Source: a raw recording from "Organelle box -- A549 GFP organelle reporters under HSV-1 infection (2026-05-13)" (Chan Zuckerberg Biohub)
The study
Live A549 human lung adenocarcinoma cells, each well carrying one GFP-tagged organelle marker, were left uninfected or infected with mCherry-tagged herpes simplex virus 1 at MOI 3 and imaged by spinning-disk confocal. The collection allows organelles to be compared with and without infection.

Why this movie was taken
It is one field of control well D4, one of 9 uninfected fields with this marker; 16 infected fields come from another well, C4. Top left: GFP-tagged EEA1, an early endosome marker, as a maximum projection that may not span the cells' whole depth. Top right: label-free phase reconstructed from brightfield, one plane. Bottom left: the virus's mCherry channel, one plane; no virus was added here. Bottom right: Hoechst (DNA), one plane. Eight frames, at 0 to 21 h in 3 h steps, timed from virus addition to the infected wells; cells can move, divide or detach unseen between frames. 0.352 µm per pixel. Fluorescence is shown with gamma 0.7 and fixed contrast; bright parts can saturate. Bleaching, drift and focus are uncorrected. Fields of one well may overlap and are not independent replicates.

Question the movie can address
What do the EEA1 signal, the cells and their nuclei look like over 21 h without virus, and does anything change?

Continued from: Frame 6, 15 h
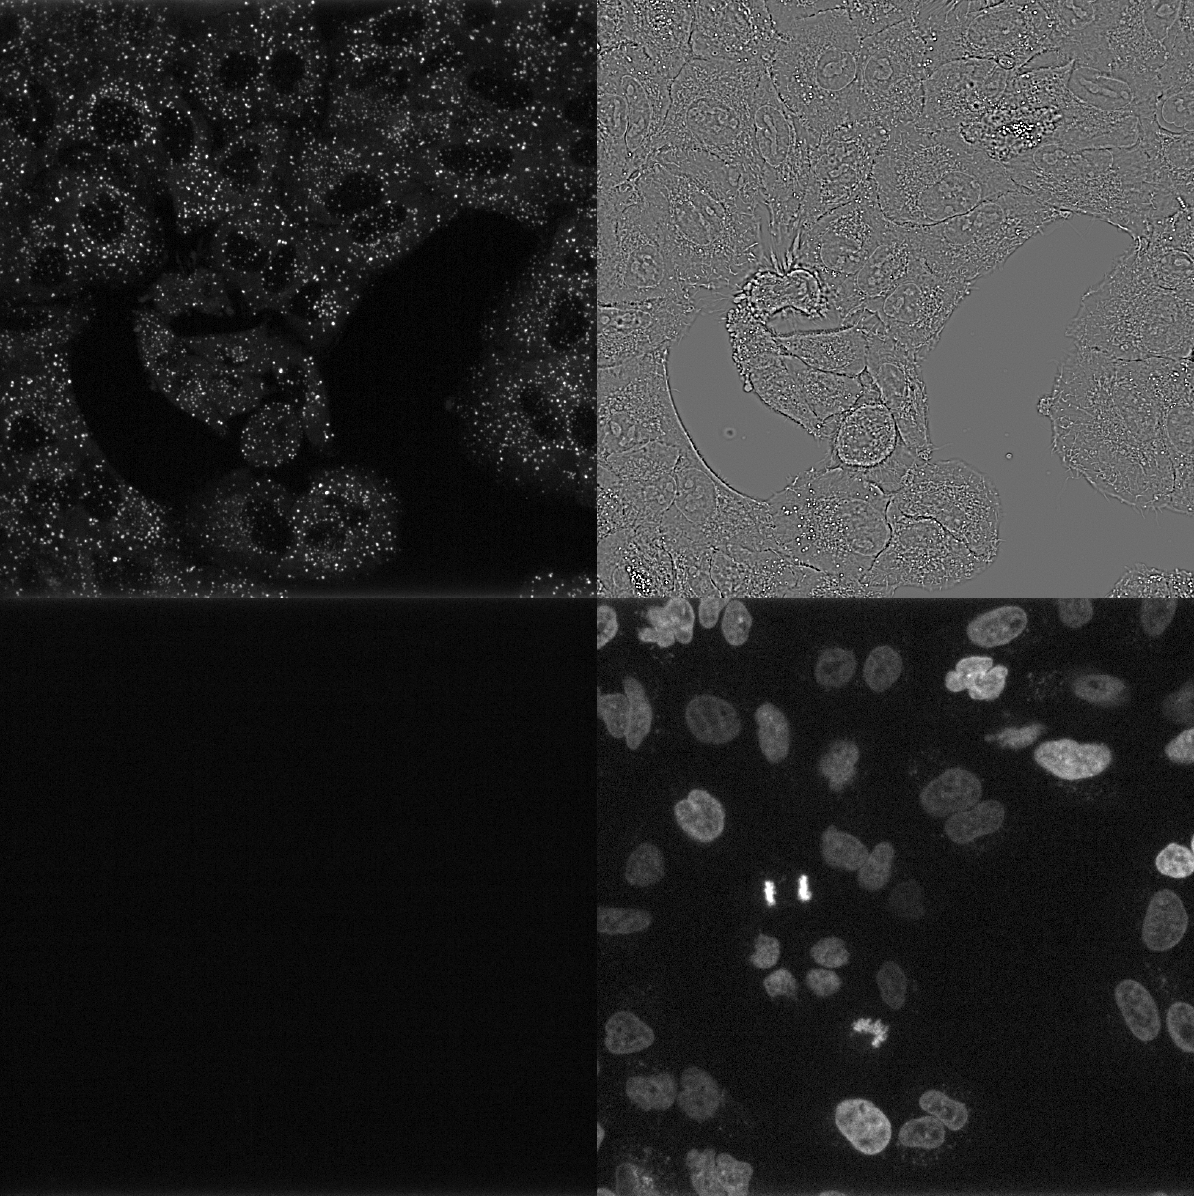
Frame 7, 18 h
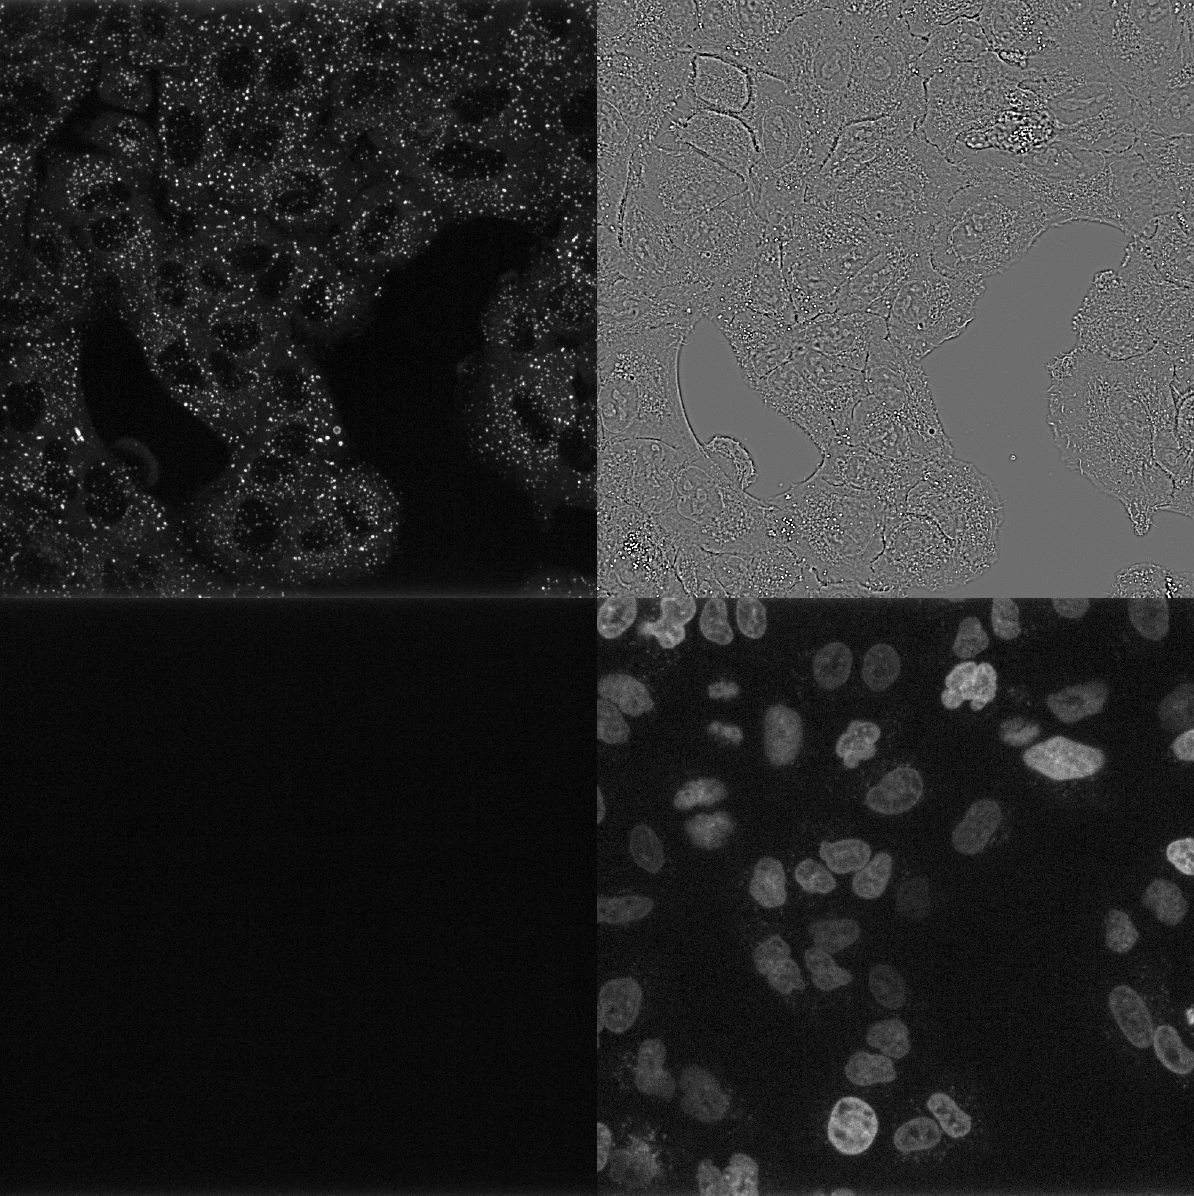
The central island's cells have finished their divisions and respread, showing that mitosis here runs to completion. The anaphase plates have become two rounded nuclei with decondensed chromatin, the condensed chromosomes below have given way to a nuclear pair, and all four earlier sister nuclei persist. EEA1 spots in the anaphase cell's daughters are back to their strength before division, so the dimming there was temporary.

Division has also occurred elsewhere. In the upper left island, two small, compact nuclei sit in facing cells with sharp borders, probably late in cytokinesis, and a bright nucleus below them has become a pair. The right island probably gained another pair, and a rounded cell at its far edge holds compact, bright chromatin, probably in mitosis. In the upper right island, an oval nucleus above the very bright lobed one has become two, together holding a similar amount of Hoechst.

The two nuclei of the upper right lobe have moved apart to about 30 µm between centres, each in its own ring of EEA1 puncta, so they belong to separate cells. The refractile cell's chromatin is a smaller, smoother oval, which fits deformation by vacuoles but does not exclude death. At the central island's free edge, one EEA1 ring about 3 µm across coincides with a round vacuole in phase, probably an enlarged endosome or macropinosome. mCherry stays dark.

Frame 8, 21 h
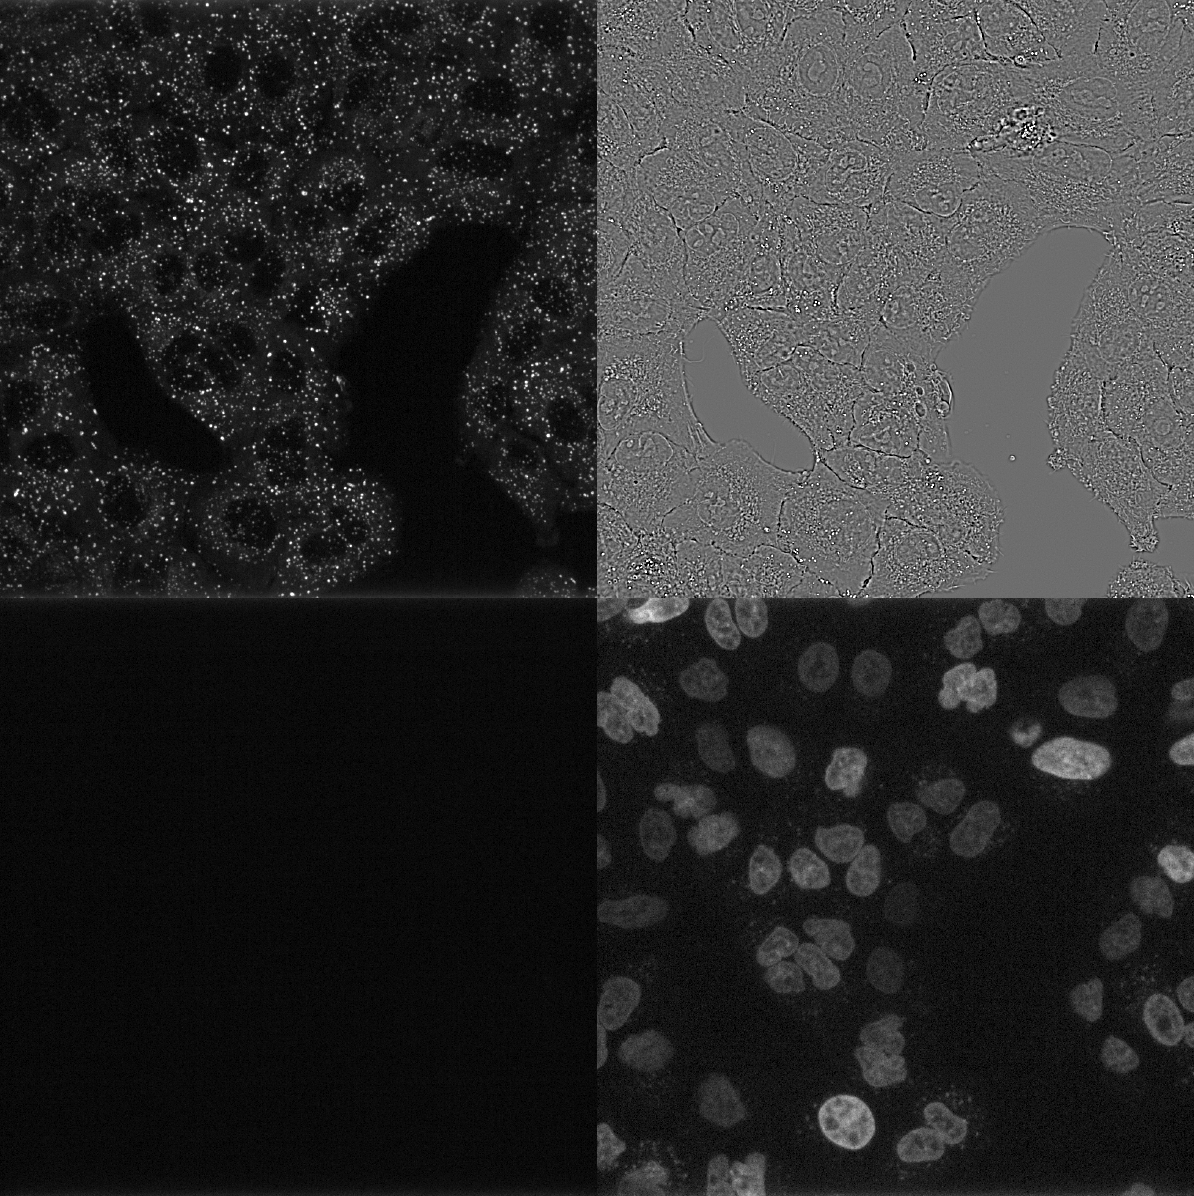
The uninfected cells keep dividing and closing gaps to the end, with their early endosomes still punctate. In the upper left island, the two compact nuclei have become larger, fainter ovals and the sharp borders have relaxed, so late cytokinesis has given way to respread daughters. In the former upper right lobe, one of the two cells has probably divided again: two smaller nuclei replace its oval nucleus, each with about half its Hoechst signal, while the other is unchanged. If this cell was born in the lobe's first division, its cycle took about 15–21 h. In the right island, two small nuclei and a new boundary occupy what was one broad cell, also probably a division, and two nuclei have replaced the compact chromatin at its far edge.

The curled cell margin on the lower left has been replaced by a flat sheet, narrowing the gap there. At the central island's free edge, rounded blebs or vacuoles have appeared near where the EEA1 ring was, without nearby chromatin condensation; the ring itself is no longer evident. The refractile cell's chromatin is now a small crescent, consistent with vacuole compression, though slow death remains possible.

Over 21 h, EEA1 spot density holds at 8–9 per 100 µm² of cell area and mCherry stays dark, so division, edge remodelling and lobed nuclei all belong to this control field's baseline.

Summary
Early endosomes receive internalised membrane and fluid and sort them for recycling or degradation. EEA1 is known from other work to tether these endosomes through Rab5 and PI3P (PMC12162657), so its puncta mark the compartment's location. At 0 h the A549 cells form islands with scattered, EEA1-positive endosomes. They then divide, spread and rearrange their edges. The upper right lobe has two nuclei instead of one by 3 h, and probable divisions follow in the upper left and central islands by 6 h. Compact sister chromatin bodies appear at 9 h. At 15 h the central island holds an anaphase cell, a cell with condensed chromosomes, and two probable new sister pairs. By 18 h these daughters have decondensed nuclei and have respread, and further divisions appear in the other islands to 21 h, probably including a second one in the upper right lobe. The islands merge progressively, leaving two main gaps at 21 h. EEA1 stays punctate and largely excluded from nuclei; its spots dim clearly only in the 15 h anaphase cell, and recover in its daughters. mCherry stays dark.

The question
The movie answers this clearly for this field. EEA1 is punctate and cytoplasmic throughout, at 8–9 spots per 100 µm² of cell area, with no lasting collapse or dispersal; mean EEA1 signal per area ends about a fifth lower, which spreading or bleaching could explain. Nuclei rise from roughly 38 to 59 and open substrate falls from 36% to 12%, mainly through apparent division and spreading, though immigration may contribute. Nuclei are mostly oval, with persistent lobed examples; mitosis is clearest at 15 h. Hoechst fades by about half over the first 12 h even in a pair that does not divide, so dimming alone does not show DNA partitioning. Two other fields of this well gave similar spot densities and also filled in, but they are not independent replicates. In one infected field the same spot count fell from 8.2 to 2.2 per 100 µm², so the measure can detect loss of puncta. Endosome size and EEA1 amount per cell would need full-depth imaging.

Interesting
1. Four central island cells divide within about 3 h around 15 h, and the anaphase cell's EEA1 spots are dimmer than before or after. Endosome fusion or PI3P may change in mitosis, while shared ancestry may explain the timing. The cluster is clear; the EEA1 effect rests on one cell and is absent in the rounded cell with condensed chromosomes and in the new sisters. Full-depth, five-minute imaging with a PI3P probe and lineage tracking would test both.

2. An intensely Hoechst-bright, lobed nucleus in the upper right island persists to 21 h in a cell that stays flat. It dims about as much as nuclei that do not divide, so its fading says little about its chromatin. It may be polyploid or misshapen rather than dying. Persistence is fairly certain, the cause is not. DNA content, lamin staining and a caspase reporter would distinguish these.

3. Fine Hoechst specks surround several nuclei, notably the lower pair at 21 h. They could be mitochondrial DNA, dye in lysosomes, DNA debris or mycoplasma. Their presence is moderately certain, their identity unknown. Co-staining for mitochondria and lysosomes, DNase treatment of fixed, permeabilised cells, and mycoplasma PCR would help.

